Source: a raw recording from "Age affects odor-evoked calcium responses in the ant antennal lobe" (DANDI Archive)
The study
The authors image calcium in the antennal lobe of living clonal raider ants (Ooceraea biroi) of about two weeks (nurse-like) or two months (forager-like), to test whether odour coding differs between these ages. Ants received five general odorants, two alarm pheromones or paraffin oil solvent; odours were at 3% or 48%.

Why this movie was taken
It is one trial of many in that collection, not chosen for what it shows. A 61-day-old worker (clonal line B; ie1-DsRed, ObirOrco-QF2, 15xQUAS-GCaMP6s) was given 3% 4-methyl-3-heptanol, an alarm pheromone, triggered from 2.4 to 7.4 s. GCaMP6s reports calcium in Orco-positive olfactory sensory axons in the glomeruli. Right antennal lobe, two-photon; up is lateral, right is anterior, though the picture may be rotated or mirrored. Top row: mean of 4 planes 25-70 µm deep; bottom: mean of 4 planes 85-130 µm deep. Left: fluorescence, contrast set separately per row. Right: dF/F against the first 3 volumes (dark grey no change, brighter a rise, black a fall), smoothed. 40 volumes, 1.21 s apart, 0-47.18 s; 0.385 µm per pixel. Only 8 of 33 planes are used, so some glomeruli are missed. Planes were aligned in x and y only; depth shifts can cause flicker or lobe-wide mottling, and bleaching can cause slow dimming.

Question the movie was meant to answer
Does calcium in the antennal lobe change around the odour delivery in this older ant, and if so where, when and for how long?

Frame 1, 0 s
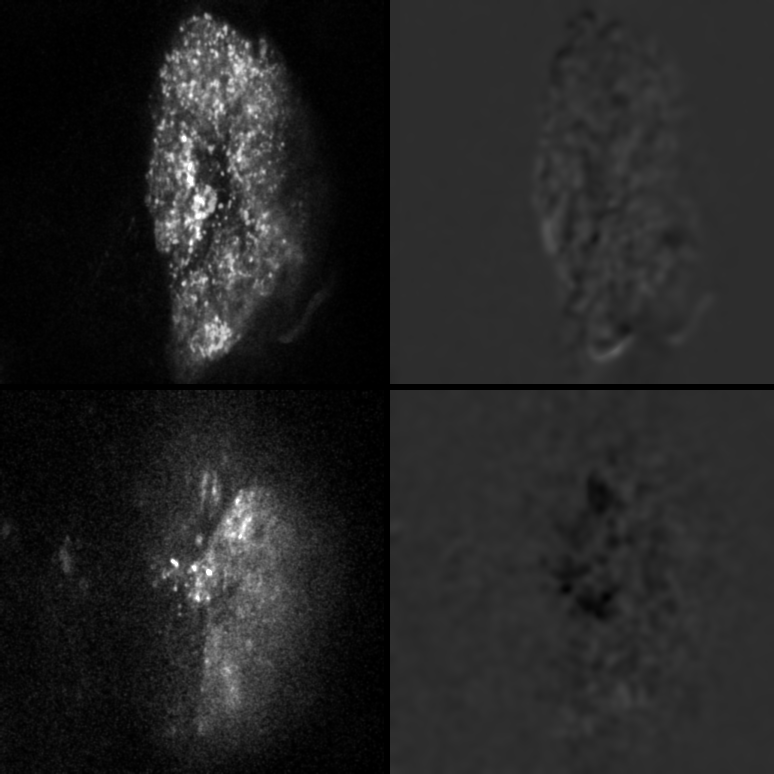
The Orco-positive olfactory sensory axons of this forager-aged ant are at rest, before the odour arrives. Their cell bodies lie in the antenna, where odorant receptors paired with Orco open cation channels when odour binds. Spikes then travel to the antennal lobe, and calcium enters the terminals and drives transmitter release. In insects generally, axons sharing a receptor converge on one glomerulus, so an odour becomes a pattern of active glomeruli; clonal raider ants have about 500. GCaMP6s shows the input to this map, not the output of the projection neurons.

Resting GCaMP6s fluorescence outlines the superficial lobe as densely packed, punctate axon terminals around a darker core, probably tracts or tissue without Orco axons. Deeper, signal is sparser and hazier, with a few bright clusters. The superficial dF/F is nearly flat, its thin edge arcs fitting slight tissue movement.

Several deep patches near those clusters sit below baseline. Because baseline averages this volume with the next two, they must brighten shortly afterwards, through spontaneous calcium, a depth shift, or an early response in the third volume, which starts around the trigger. The test is whether 4-methyl-3-heptanol, an alarm signal, recruits a few glomeruli or many.

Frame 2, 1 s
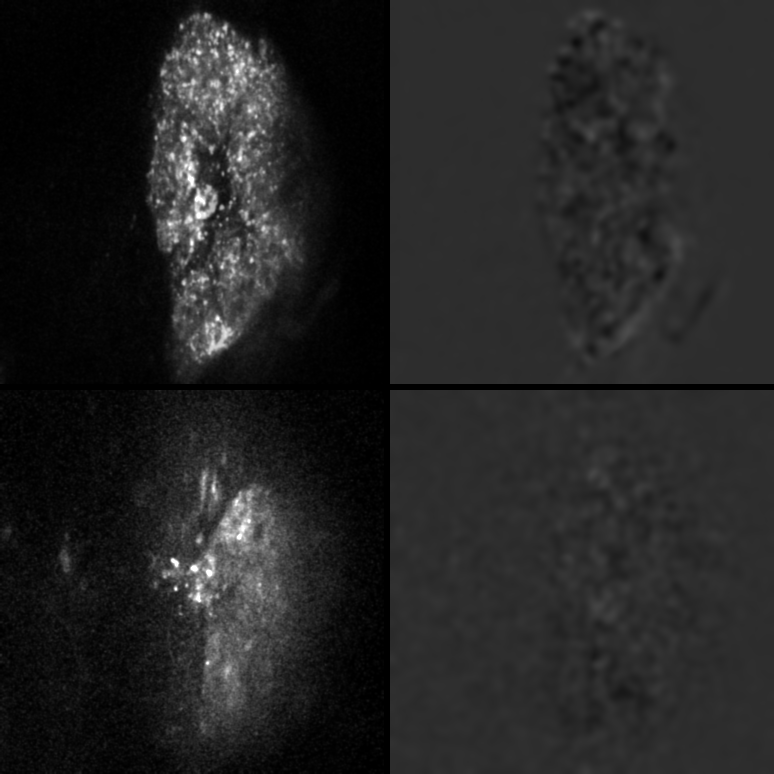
The sensory axons are still in clean air, about a second before the trigger, and no glomerulus shows a convincing calcium rise. The deep patches that began below baseline have come back close to it, so at least part of their brightening precedes odour delivery and cannot be a response to 4-methyl-3-heptanol. Because the three baseline volumes must average to zero, those patches should be somewhat above baseline in the next volume, so a modest rise there would not by itself be evidence of odour.

The superficial terminals now show fine, scattered dips across the lobe, with weak rims along its edge, while the thin strand beside the lobe fades and the rounded terminal cluster next to the dark core looks more ring-like. Such changes in texture fit the brain shifting slightly in depth, perhaps from muscle or haemolymph movement, better than receptor-specific input. Spontaneous axon firing could still contribute to the deep change.

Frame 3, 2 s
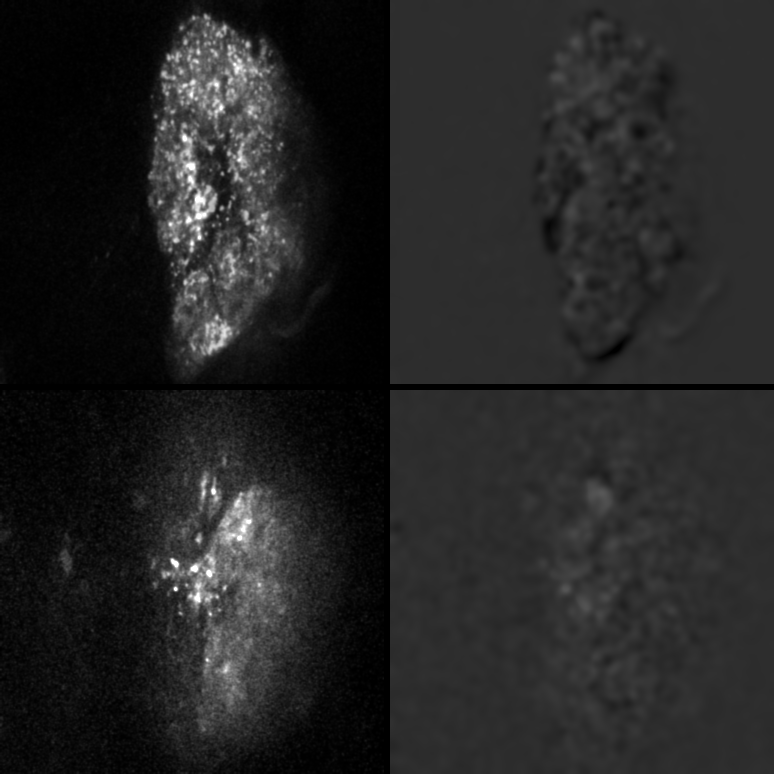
The sensory axons are at the moment of odour triggering, and no glomerulus yet shows a convincing calcium rise. This volume begins at about 2.4 s, but vapour must still reach the antenna and spikes must load the terminals with calcium, so little response is expected. Any early response would also be muted, because this volume is part of its own baseline.

In the deeper lobe, a patch over the elongated, probably axonal, profiles and weaker ones over the bright puncta rise slightly. This is the modest rise the baseline arithmetic predicted, continuing a trend that began in clean air, so it is not evidence for 4-methyl-3-heptanol.

The superficial lobe changes texture more than it did a volume earlier. Its scattered dips are rearranged but no fewer, the strand beside it reappears, and dark crescents lie along its tapered end and over the edge of a compact patch of terminals on one flank, about 10% below baseline. Bands hugging the border, rather than filling glomeruli, point to the brain shifting, so the earlier dips were probably movement too. The shift began before the odour and so enters the baseline itself.

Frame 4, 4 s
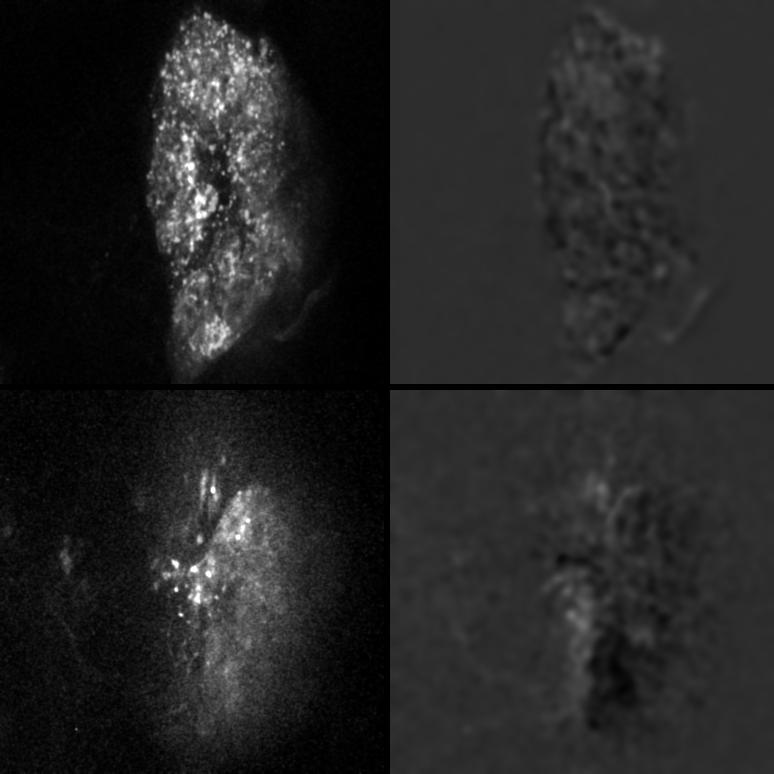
The deep antennal lobe has probably shifted within the head about a second after the trigger, and no calcium response to 4-methyl-3-heptanol can be separated from that movement. The axon-rich neuropil falls sharply along its border while a strip just outside it rises. In the fluorescence, that border blurs and spreads, some terminal puncta fade, and fine fibres appear beside the lobe, as if different tissue had entered the imaged planes. Odours can suppress some insect sensory neurons, but suppression would not explain the fibres or this side-by-side rise and fall.

A modest rise among the bright deep puncta could hide real input. The rise over the elongated profiles is weaker evidence, because it began by the trigger volume. Superficial terminals show only faint mottling, with no clear glomerulus-shaped increase. The ant may have moved its muscles in reaction to the odour or airflow, but the frames cannot show this. A response should persist after the lobe settles.

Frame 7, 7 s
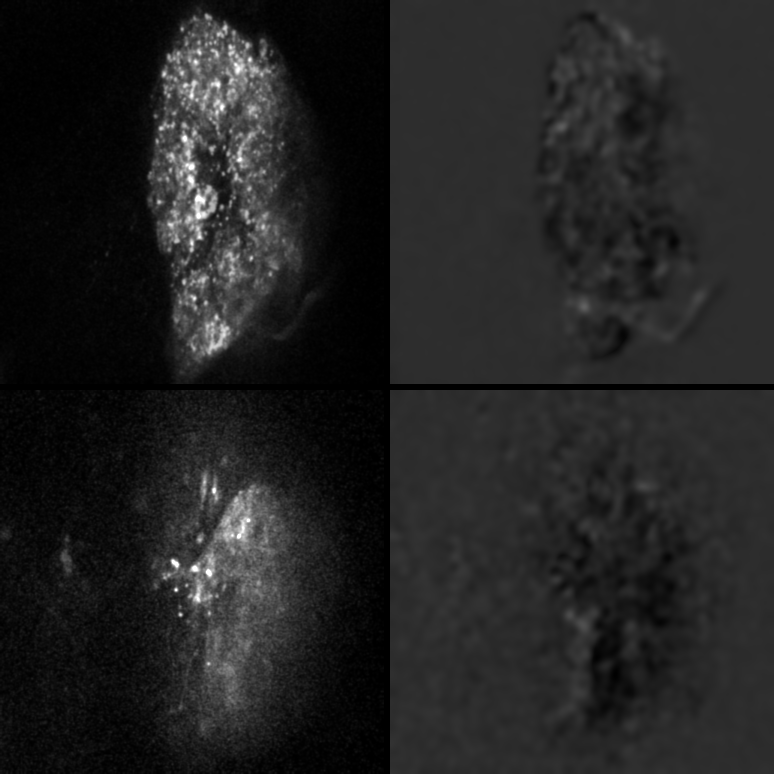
The sensory axons have now had almost the full odour pulse without building a calcium rise that can be assigned to a glomerulus. The test set at 4 s has come out mostly negative: the rise among the bright deep puncta lasts another volume, weakens, and by now has given way to scattered dips, while the strip along the neuropil border also fades. Receptor adaptation could end a real response during a pulse, but the neighbouring neuropil falls too and fine structures drop in and out, so continued movement explains this better.

The superficial terminals show patchy dips on one flank. Their tapered end darkened sharply, then partly recovered, with a small rise beside it over the last two volumes. That spot is the best candidate for local input, but its pairing with the dark crescent suggests displaced tissue.

Earlier imaging in this species found that alarm pheromones activate only a few glomeruli, so a response could lie in unsampled planes. Bleaching may add to the broad dimming.

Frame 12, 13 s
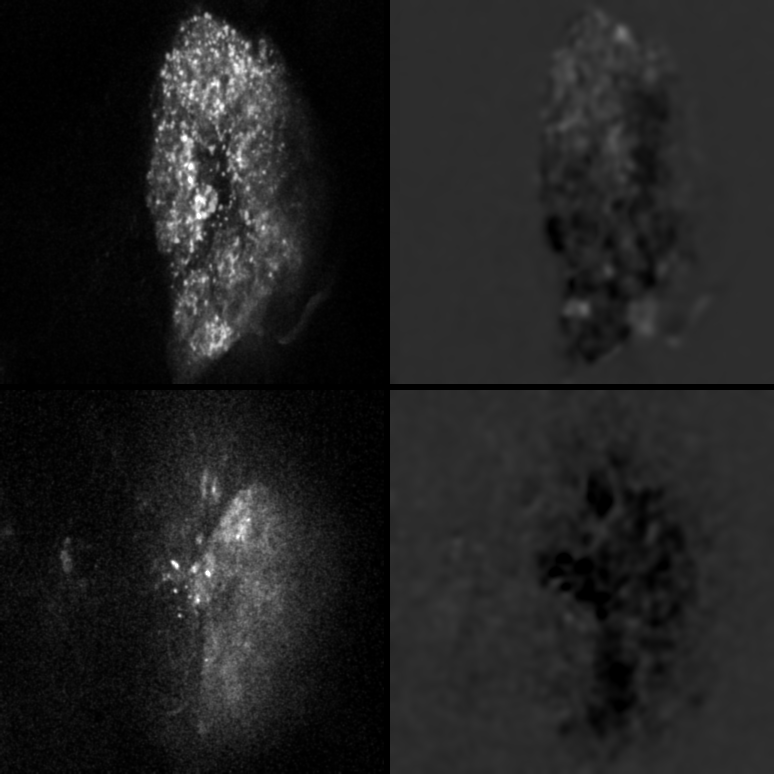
The sensory axons have been without the odour pulse for about 5 s, and still no glomerulus has shown a rise tied to it. Instead, fluorescence falls further below baseline. The bright deep puncta and elongated profiles darken just after the trigger ends, recover slightly by 10-11 s, then reach their lowest level now, 17-19% below baseline, as the profiles blur. Firing suppressed after the odour could lower calcium, as in some insect sensory neurons, but this wavering loss is about as large in the neighbouring neuropil as in the puncta. Movement out of the imaged planes, on top of bleaching, probably explains it better.

The superficial lobe dims mainly toward its tapered end while the opposite end rises faintly at 12-13 s, perhaps because it is tilting. On one flank a compact patch of terminals, about 8 by 13 µm and so possibly a glomerulus, has sunk to 15-17% below baseline while its outline stays in place. Its decline began before the trigger, so odour did not start it; slow depth drift or falling tonic calcium could.

The small tapered-end rise, my best candidate at 7 s, faded and returned only at 12-13 s, now with a new patch across the lobe's border. That timing makes odour-driven input less likely, though a late or spontaneous calcium rise remains possible.

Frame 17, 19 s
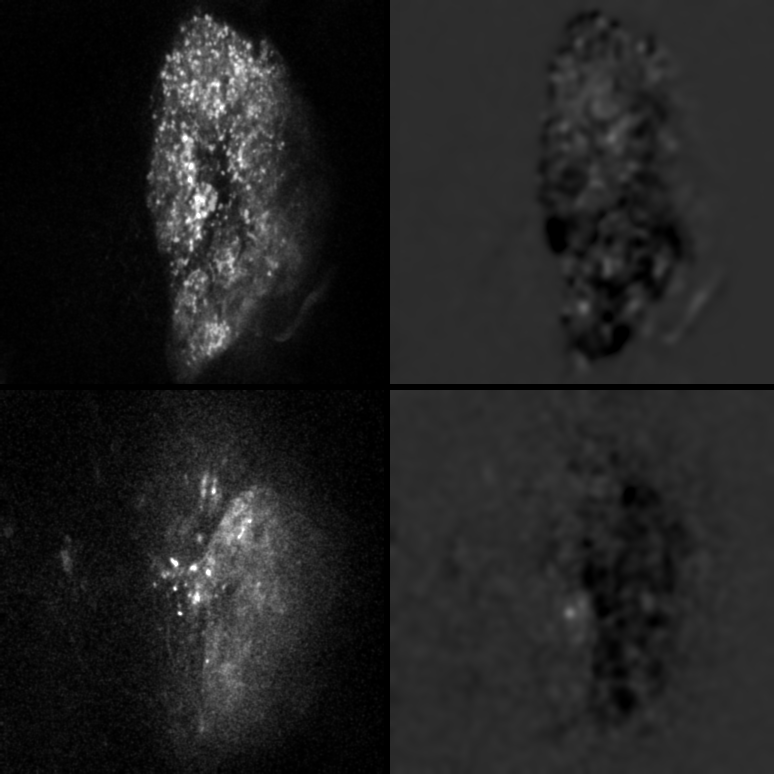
The sensory axons still show no calcium rise that can be tied to 4-methyl-3-heptanol, and the deep lobe now gives better evidence that movement causes its rises and falls. From their 13 s low, the elongated profiles return almost to baseline and the deep puncta recover partly by 16-17 s; all darken together at 18 s, then return within one volume, with the profiles sharp again. Axons silenced after the odour would not explain why structure and brightness return together, so the 13 s low was probably one of several excursions out of the imaged planes.

A small spot beside the puncta rises from 15 s, falls by about half at 18 s and returns at 19 s. A late or spontaneous calcium rise is possible, but it weakens just as its neighbours darken, which suggests that at least its dip is shared displacement.

The broader deep neuropil stays dim, through residual shift, bleaching or both. Superficially, the tapered half stays dark or darkens further, while the patch across its border peaks at 16 s and fades, leaving the adjacent strand clearer. The small tapered-end rise weakens to 18 s and is back as a point by 19 s, in step with the deep excursion, which further weakens it as a candidate for odour input.

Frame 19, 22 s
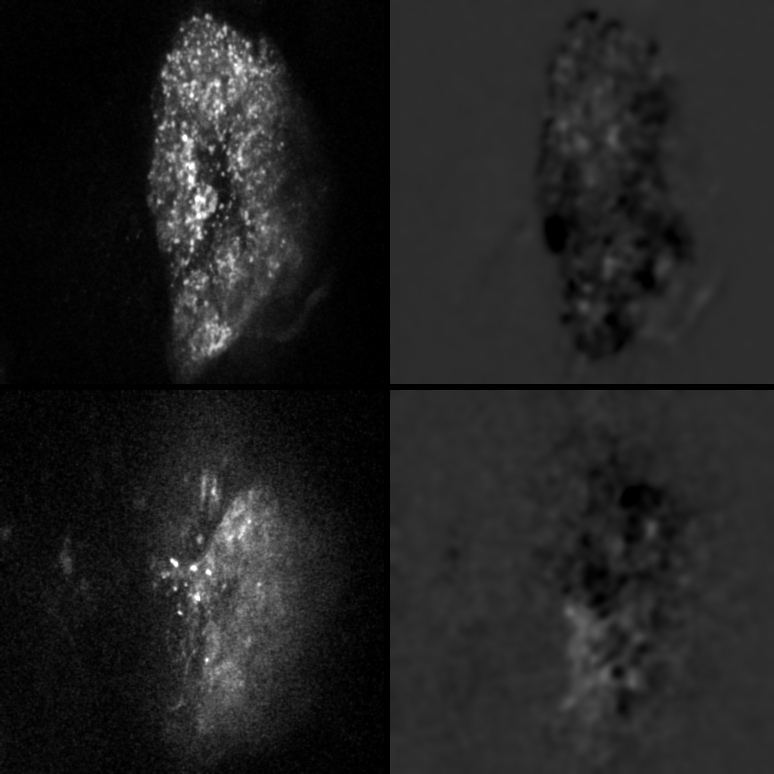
The deep antennal lobe is probably shifting again, about 14 s after the odour ended, rather than receiving late sensory input. By 21 s a strip just outside the neuropil border rises while the adjoining neuropil stays low, much like the pairing at 4 s. By 22 s the rise has spread across the border into the half of the deep neuropil beyond the bright puncta, while the neuropil nearest the elongated profiles stays dark. The fluorescence shows fine fibres along that border and a blurrier edge, as if other tissue had entered the imaged planes. GCaMP6s could rise this fast, but calcium alone would not redraw the border.

The small spot from 15-19 s now forms the head of this strip, which further weakens it as a spontaneous calcium event. Part of the dim neuropil regained baseline within one volume, so bleaching alone cannot explain its dimness.

Superficial terminals change little, keeping their dips and no glomerulus-shaped rise.

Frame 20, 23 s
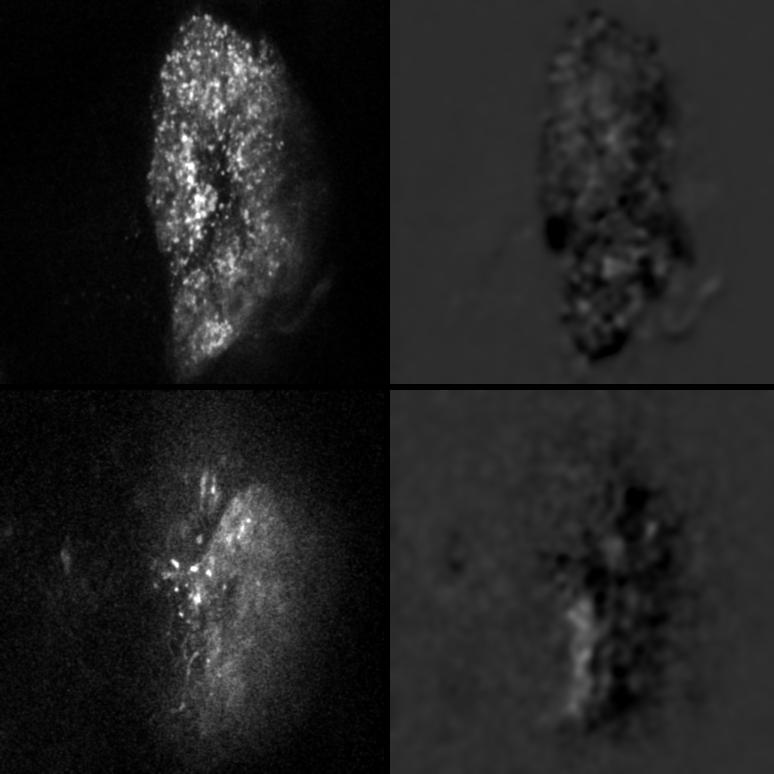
The deep antennal lobe is still being displaced, and the sensory axons show no late response to 4-methyl-3-heptanol, about 16 s after the pulse ended. The rise that had spread into the neuropil beyond the bright puncta has reversed within one volume, leaving that tissue below baseline, while the strip along its border becomes brighter and narrower. In the fluorescence, a curved fibre and its thin neighbours sharpen within that strip as the adjoining neuropil becomes more diffuse. Calcium in the fibres could add to the rise, but sharper fibres beside fading neuropil are better explained by fibres entering the imaged planes as the neuropil moves out. They may be Orco-positive axons running along the lobe's surface, though their identity is a guess.

Superficial terminals in the tapered half also change texture, with a dark crescent hugging the tip and small rises mixed among dips. This again resembles a slight shift, not receptor-specific input filling a glomerulus.

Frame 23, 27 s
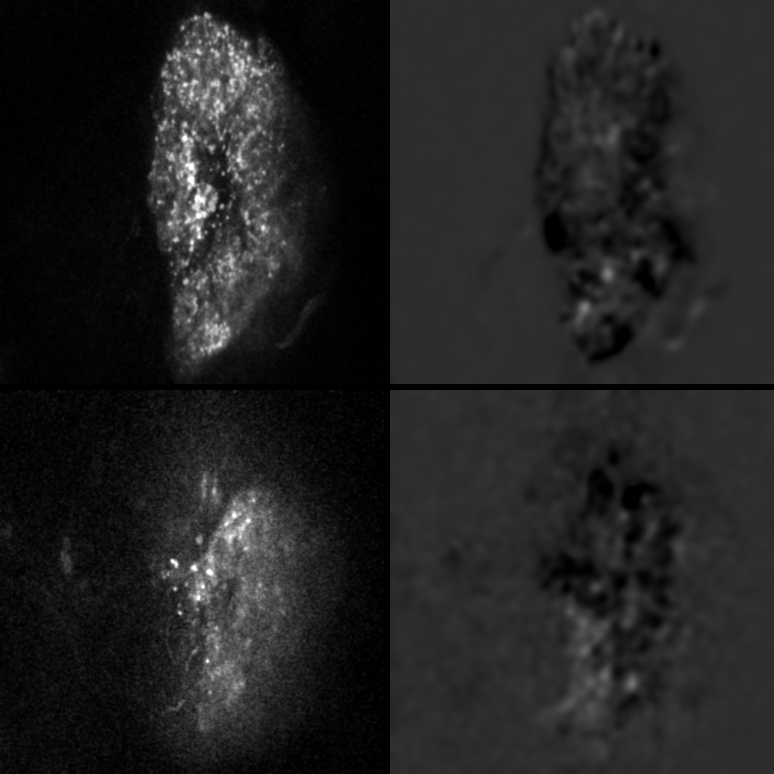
The deep antennal lobe is now drifting more slowly after its abrupt shift at 22-23 s, and the sensory axons, about 19 s past the pulse, show no response that can be tied to 4-methyl-3-heptanol. The curved fibre and another near the strip's far end are clearest at 24 s, then lose contrast unevenly as the border strip weakens and broadens into the neighbouring neuropil. Meanwhile the elongated profiles dim and blur, and the bright puncta, already below baseline, sink further to about 14% below by 27 s. Fading calcium in the fibres could lower the strip, but would not also blur the profiles, so a changing depth or tilt explains this better.

Superficially, the strand beside the lobe gives more direct evidence, because it straightens and changes position relative to the terminals. Two compact rises near the tapered end strengthen to peaks of about 45% by 27 s beside a persistent dark crescent. They could be spontaneous terminal calcium, but are too late and too close to moving tissue to count as odour input. A new deep spot at 27 s, about 22% above baseline, had also flashed at 22 s with the earlier shift, which suggests displacement.

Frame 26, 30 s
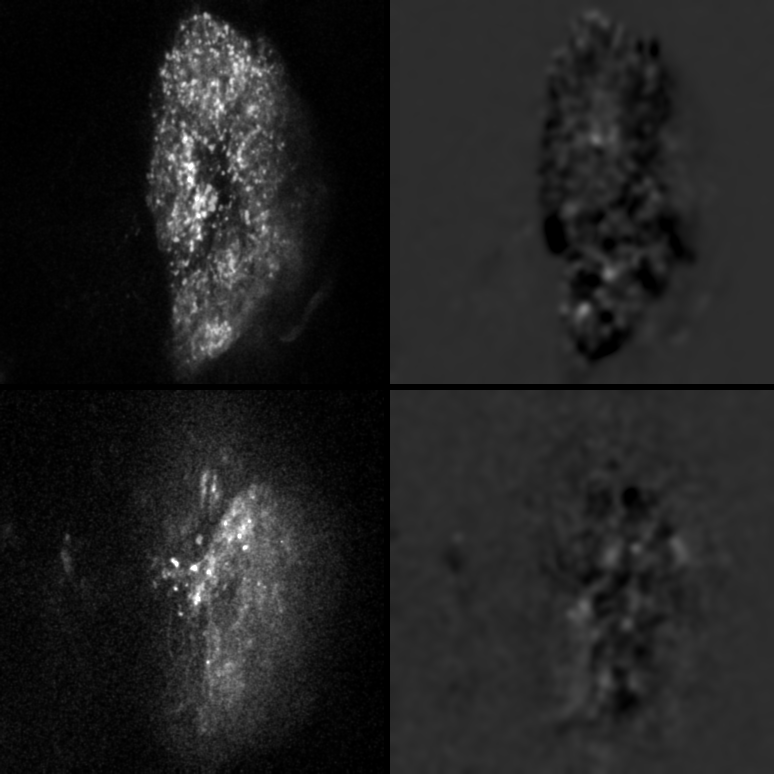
The deep antennal lobe is probably settling part of the way back toward its starting position, about 23 s after the odour ended, and the sensory axons still show no response tied to 4-methyl-3-heptanol. Over 28-30 s the bright puncta recover about half their loss, to 7% below baseline, and the elongated profiles recover and sharpen as the border strip shrinks to a small spot and its far fibre fades. Renewed axon activity could brighten the puncta, but would not also sharpen the profiles and remove a neighbouring fibre.

The deep spot I left open at 27 s is gone by 28 s, with a dip beside it, so displacement now seems likelier than spontaneous calcium. A faint rise at the opposite flank by 30 s adjoins a dark edge and is equally ambiguous.

Superficially, the two compact tapered-end rises hold their strength while dips persist as mottling and the strand shortens. A new bright point appears between the upper lobe and the dark core at 28 s and stands about 20% above baseline by 29-30 s. It sits among unmoved terminals, so spontaneous calcium is possible, although a punctum drifting into the planes would look alike. It began about 20 s after the pulse, too late for a direct response.

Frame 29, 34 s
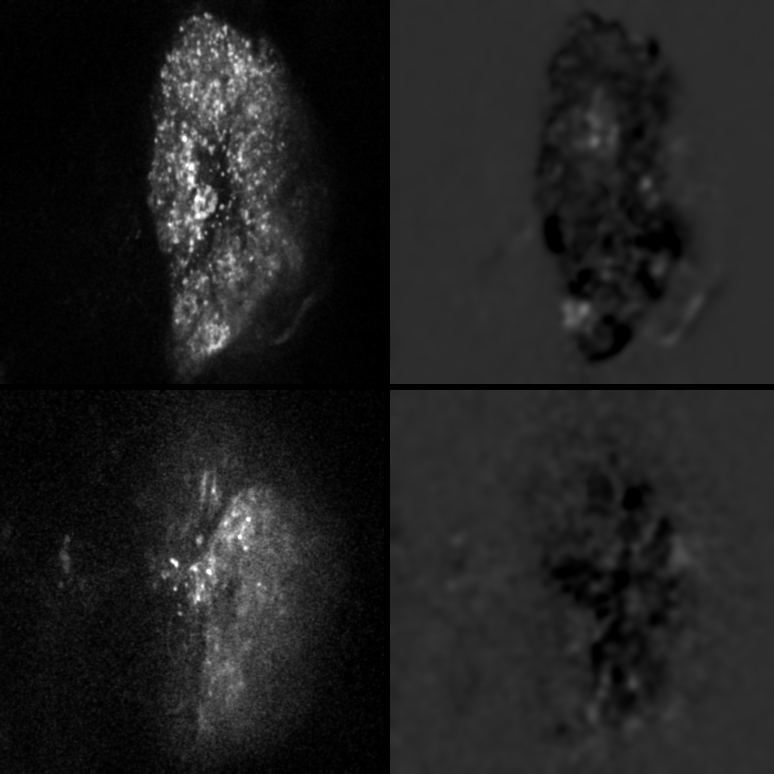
The deep antennal lobe has probably slipped out of the imaged planes again, about 26 s after the odour ended, so the settling I described at 30 s was only a pause. The elongated profiles stand near baseline and the puncta 6-8% below it until 33 s; then both fall together within one volume, and the small spot left from the border strip disappears. Silenced axons could lower calcium, but the superficial lobe changes texture in the same volume: its rounded cluster turns more ring-like and the strand beside it changes shape and position. Movement affecting both depths explains this better.

Among the superficial terminals, the bright point between the upper lobe and the dark core persists at 14-19% above baseline and stands out with a faint halo as the terminals around it dim. Because it lies away from the border and outlasts the shift, spontaneous calcium is possible, but it is too late to assign to 4-methyl-3-heptanol. At the tapered end, the rise beside the dark crescent broadens and strengthens to 33 s, whereas the second compact rise vanishes at 34 s, just as the deep lobe slips. That second rise was therefore probably displaced tissue.

